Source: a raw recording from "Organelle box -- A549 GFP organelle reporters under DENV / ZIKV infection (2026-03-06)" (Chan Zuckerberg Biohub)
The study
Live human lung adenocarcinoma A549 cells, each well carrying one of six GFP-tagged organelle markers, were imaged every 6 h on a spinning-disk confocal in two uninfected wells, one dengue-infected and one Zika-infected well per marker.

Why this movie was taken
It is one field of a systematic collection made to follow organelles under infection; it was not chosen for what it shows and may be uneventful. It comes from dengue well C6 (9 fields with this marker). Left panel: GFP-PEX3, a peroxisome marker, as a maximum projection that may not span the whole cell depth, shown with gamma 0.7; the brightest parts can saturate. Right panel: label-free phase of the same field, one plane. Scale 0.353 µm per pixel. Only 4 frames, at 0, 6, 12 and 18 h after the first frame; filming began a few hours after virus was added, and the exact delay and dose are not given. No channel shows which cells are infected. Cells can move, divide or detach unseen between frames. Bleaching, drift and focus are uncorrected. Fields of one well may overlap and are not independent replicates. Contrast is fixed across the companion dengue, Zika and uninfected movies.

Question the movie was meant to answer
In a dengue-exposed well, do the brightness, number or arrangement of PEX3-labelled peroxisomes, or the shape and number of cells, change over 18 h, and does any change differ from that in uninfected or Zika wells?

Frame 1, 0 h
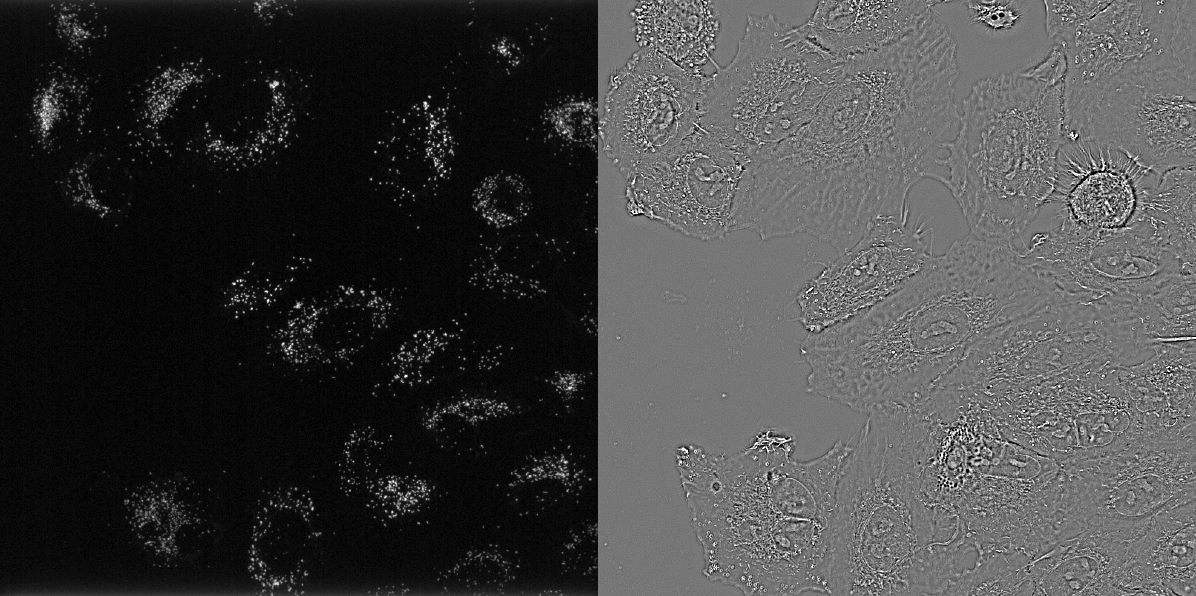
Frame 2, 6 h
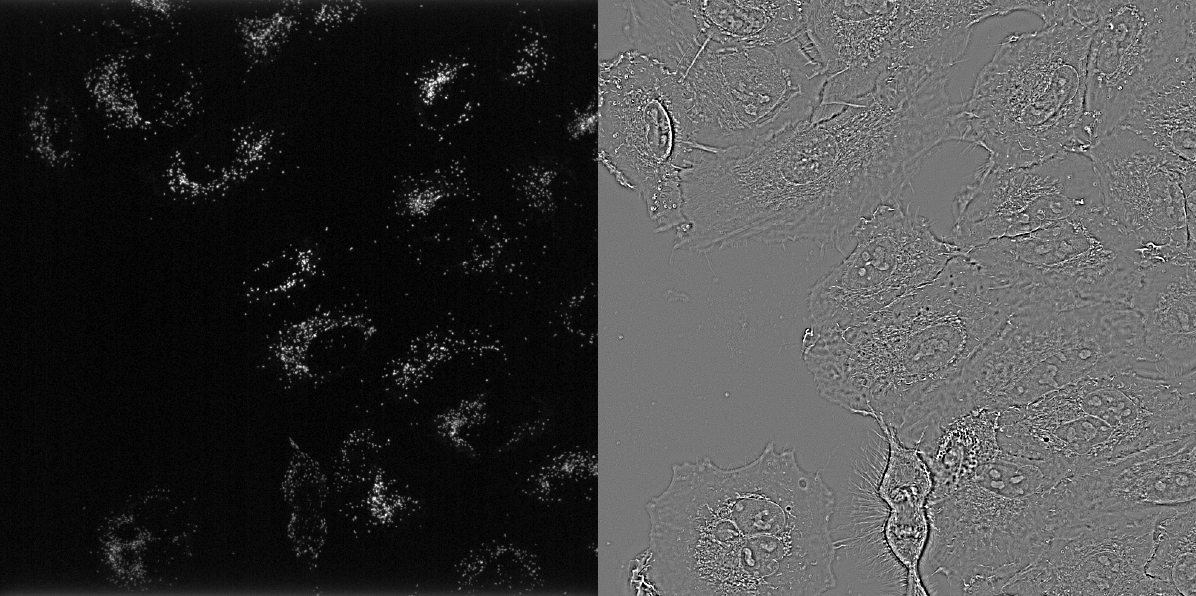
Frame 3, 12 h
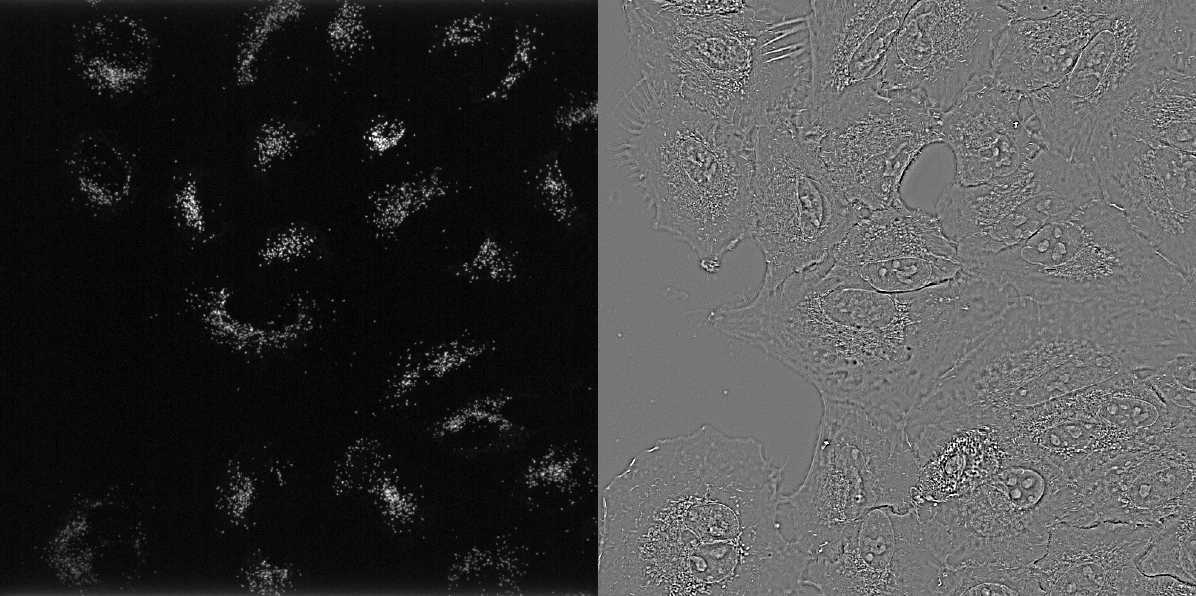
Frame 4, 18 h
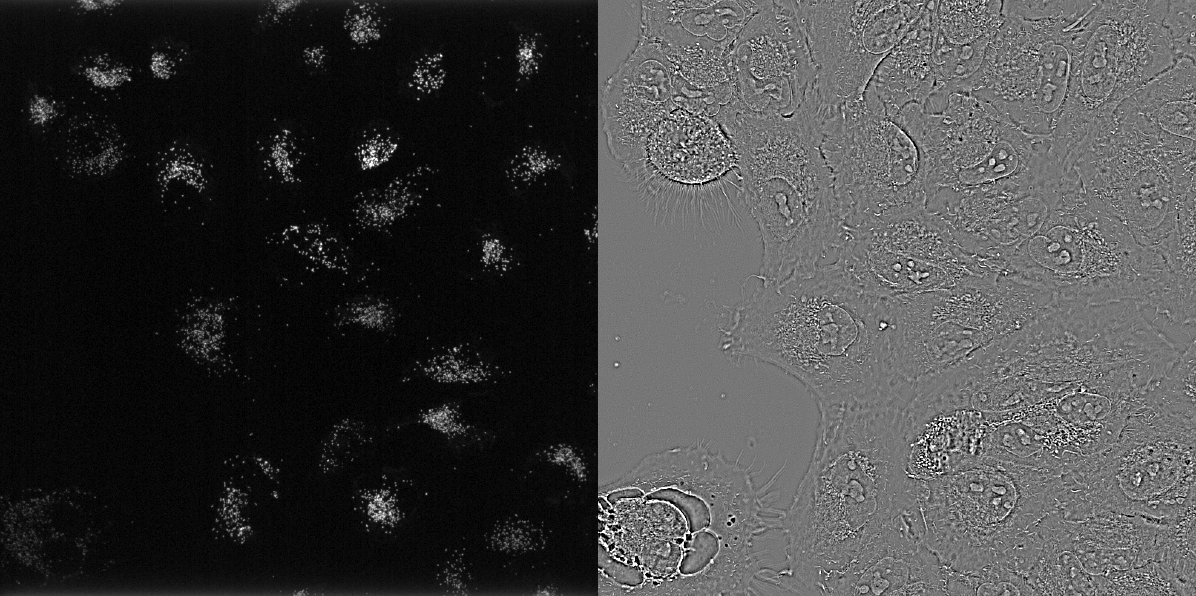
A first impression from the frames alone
A giant multinucleate cell forms huge vacuoles within 6 h after a steady dimming of its peroxisomes. The cell stays spread and attached through 12 h, then at 18 h carries very large clear compartments around its nuclear region. Its puncta grow dimmer at each step, starting before any large vacuole is visible, and end faint and scattered instead of gathered as in neighbours. If the order is real, peroxisome loss preceded the collapse of membrane organisation. Swollen ER, macropinosomes or endosomes could form such vacuoles; Zika is known to cause ER-derived vacuoles in other cells. Similar cells were noted in a Zika field and in none of three uninfected fields. Polyploidy, spreading of a thin cell, or focus could dim the signal without infection.

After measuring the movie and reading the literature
Giant cell dims its peroxisomes, then vacuolates
In a dengue-exposed culture, one giant cell with several nuclei lost about half its peroxisome marker signal over 18 hours and had large clear vacuoles around its nuclei in the last picture, but this is one cell of unknown infection status and two vacuolated cells in a Zika well were not dim, so no link between the two changes is shown.

What could not be tested comes first: infection, the nature of the vacuole membrane, and anything between frames 6 h apart. What was seen is one cell.

That cell is giant, with several touching nuclei or lobes, at the lower free edge of a dengue-exposed field. At 0, 6 and 12 h no large vacuoles are visible. At 18 h sharp-rimmed clear compartments ring its perinuclear cytoplasm, while nuclear outlines, lamella and filopodia persist. The phase image is one plane, so an earlier start outside it is possible.

Its peroxisomes dimmed beforehand. Median PEX3 spot contrast was 50, 35, 33 and 26 over the four frames, against 70-82 for other spots in the field. The middle step is within scatter (p=0.24). Spot number did not fall at the lower threshold (97 to 98), although it did at a higher one (85 to 70), so weaker puncta are shown, not fewer. Bleaching, corner shading and lateral blur are not supported as causes, though spot width is a weak focus test. Maximum projection over an incomplete depth could have produced part of the dimming; it could not produce the phase vacuoles.

The proposed order, peroxisome loss then membrane collapse, is seen in 1 cell and in 0 of 5 other movies. Two vacuolated cells in ZIKV_6 are not dim at 18 h (medians 112 and 105), though their earlier frames are too poorly matched to tell whether they fell. The giant cell was already large and dim at the first frame. Two giants in uninfected fields neither vacuolated nor lost signal steadily, so size alone does not explain it.

A virus-associated cytopathic response is the leading inference for the vacuoles (50%): they occur in a Zika field and not in two uninfected ones, and Zika is known to cause ER-derived vacuolation (PMC6971992). But one cell in two dengue fields does not differ from none in two control fields (p about 0.3-0.4; a check and counts of). Spontaneous vacuolation of a stressed polyploid cell is close behind (40%).

Peroxisome reduction by flaviviruses is in print, mostly at 24-48 h in populations (PMC6678468; PMC8874546). The record has no paper. What is left as new is the order of two known changes in one cell. Antigen staining, dextran, an ER marker, and blind scoring of all PEX3 fields would decide.

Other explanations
1. Infection-independent stress, senescence or death of a polyploid giant cell, for example macropinosome-type vacuolation: 40%. For: giant and dim already at the first frame, at a free edge, the only case in two dengue fields. Against: no vacuoles in the giants of two uninfected fields.
2. Dimming by dilution or falling PEX3 expression in a spreading cell, unrelated to virus: 45% as cause of dimming. For: first drop coincides with puncta spreading. Against: spreading stopped after 6 h but brightness fell again by 18 h; spreading alone should not dim individual puncta.
3. Flavivirus-driven peroxisome impairment: 30% for the dimming. For: known in print. Against: starts early, puncta number does not fall, other cells of the field do not dim, no infection marker.
4. Projection depth, focus, shading or bleaching: 20% for most of the dimming. For: the projection may miss part of the cell, and the last step coincides with vacuoles that could shift organelles in depth. Against: checks. This does not produce the phase vacuoles.
5. Another cell arriving in the position: below 5%; nuclear lobes match.

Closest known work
Nearest opened: PMC6971992 (review): time-lapse and EM evidence, citing Monel 2017, that Zika causes extensive ER-derived vacuoles and paraptosis-like death. Same: large vacuoles in a flavivirus-exposed culture. Differs: Zika; no giant cell or peroxisome sequence in the passages read. Monel 2017 (PMC5470047) was tried but is not in the open collection.
PMC6678468 (opened passages): Zika reduces PMP70 puncta 60-70% at 48 h in fetal astrocytes and lowers PEX3 from 24 h. Same: falling PEX3. Differs: fixed populations, later, number rather than brightness, no vacuoles.
PMC8874546 (opened passages): cites peroxisome decrease in DENV, ZIKV and WNV infection; Zika capsid reduces peroxisomes in A549. Differs: capsid overexpression, fixed cells.
PMC7508361 (opened passages): Zika-infected human myoblasts, paraptosis-like vacuolation at 48 h. Differs in virus, cell, time.
PMC9431523 (opened passages): Zika effect in A549, impedance falls from about 24 h with rounding; no vacuoles in the passages.
PMC9267113 (abstract only): drug-induced vacuolation in A549 without virus.
PMC6199859 (abstract only): polyploid giant A549 cells.
PMC8121593 (abstract only): dengue exposure vacuolates blood phagocytes.
Left as new: only the order dimming then vacuoles, in one cell.

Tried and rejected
Automatic vacuole detectors failed to isolate the visible vacuoles or fired on other structures, in uninfected fields too, so their counts are not used. Spot count depends on threshold: 85 to 70 at threshold 20, 97 to 98 at 12, so loss of number is not claimed. Zika 3 of about 35 versus 0 of about 70, p=0.03, uses rough counts from one well and is not relied on. Following the Zika cells back to 12 h gave too few spots and wide intervals. The search for dengue vacuolation found no epithelial case. A correction to my first draft: this cell's cluster is the lowest scored (44), not second to the 45.

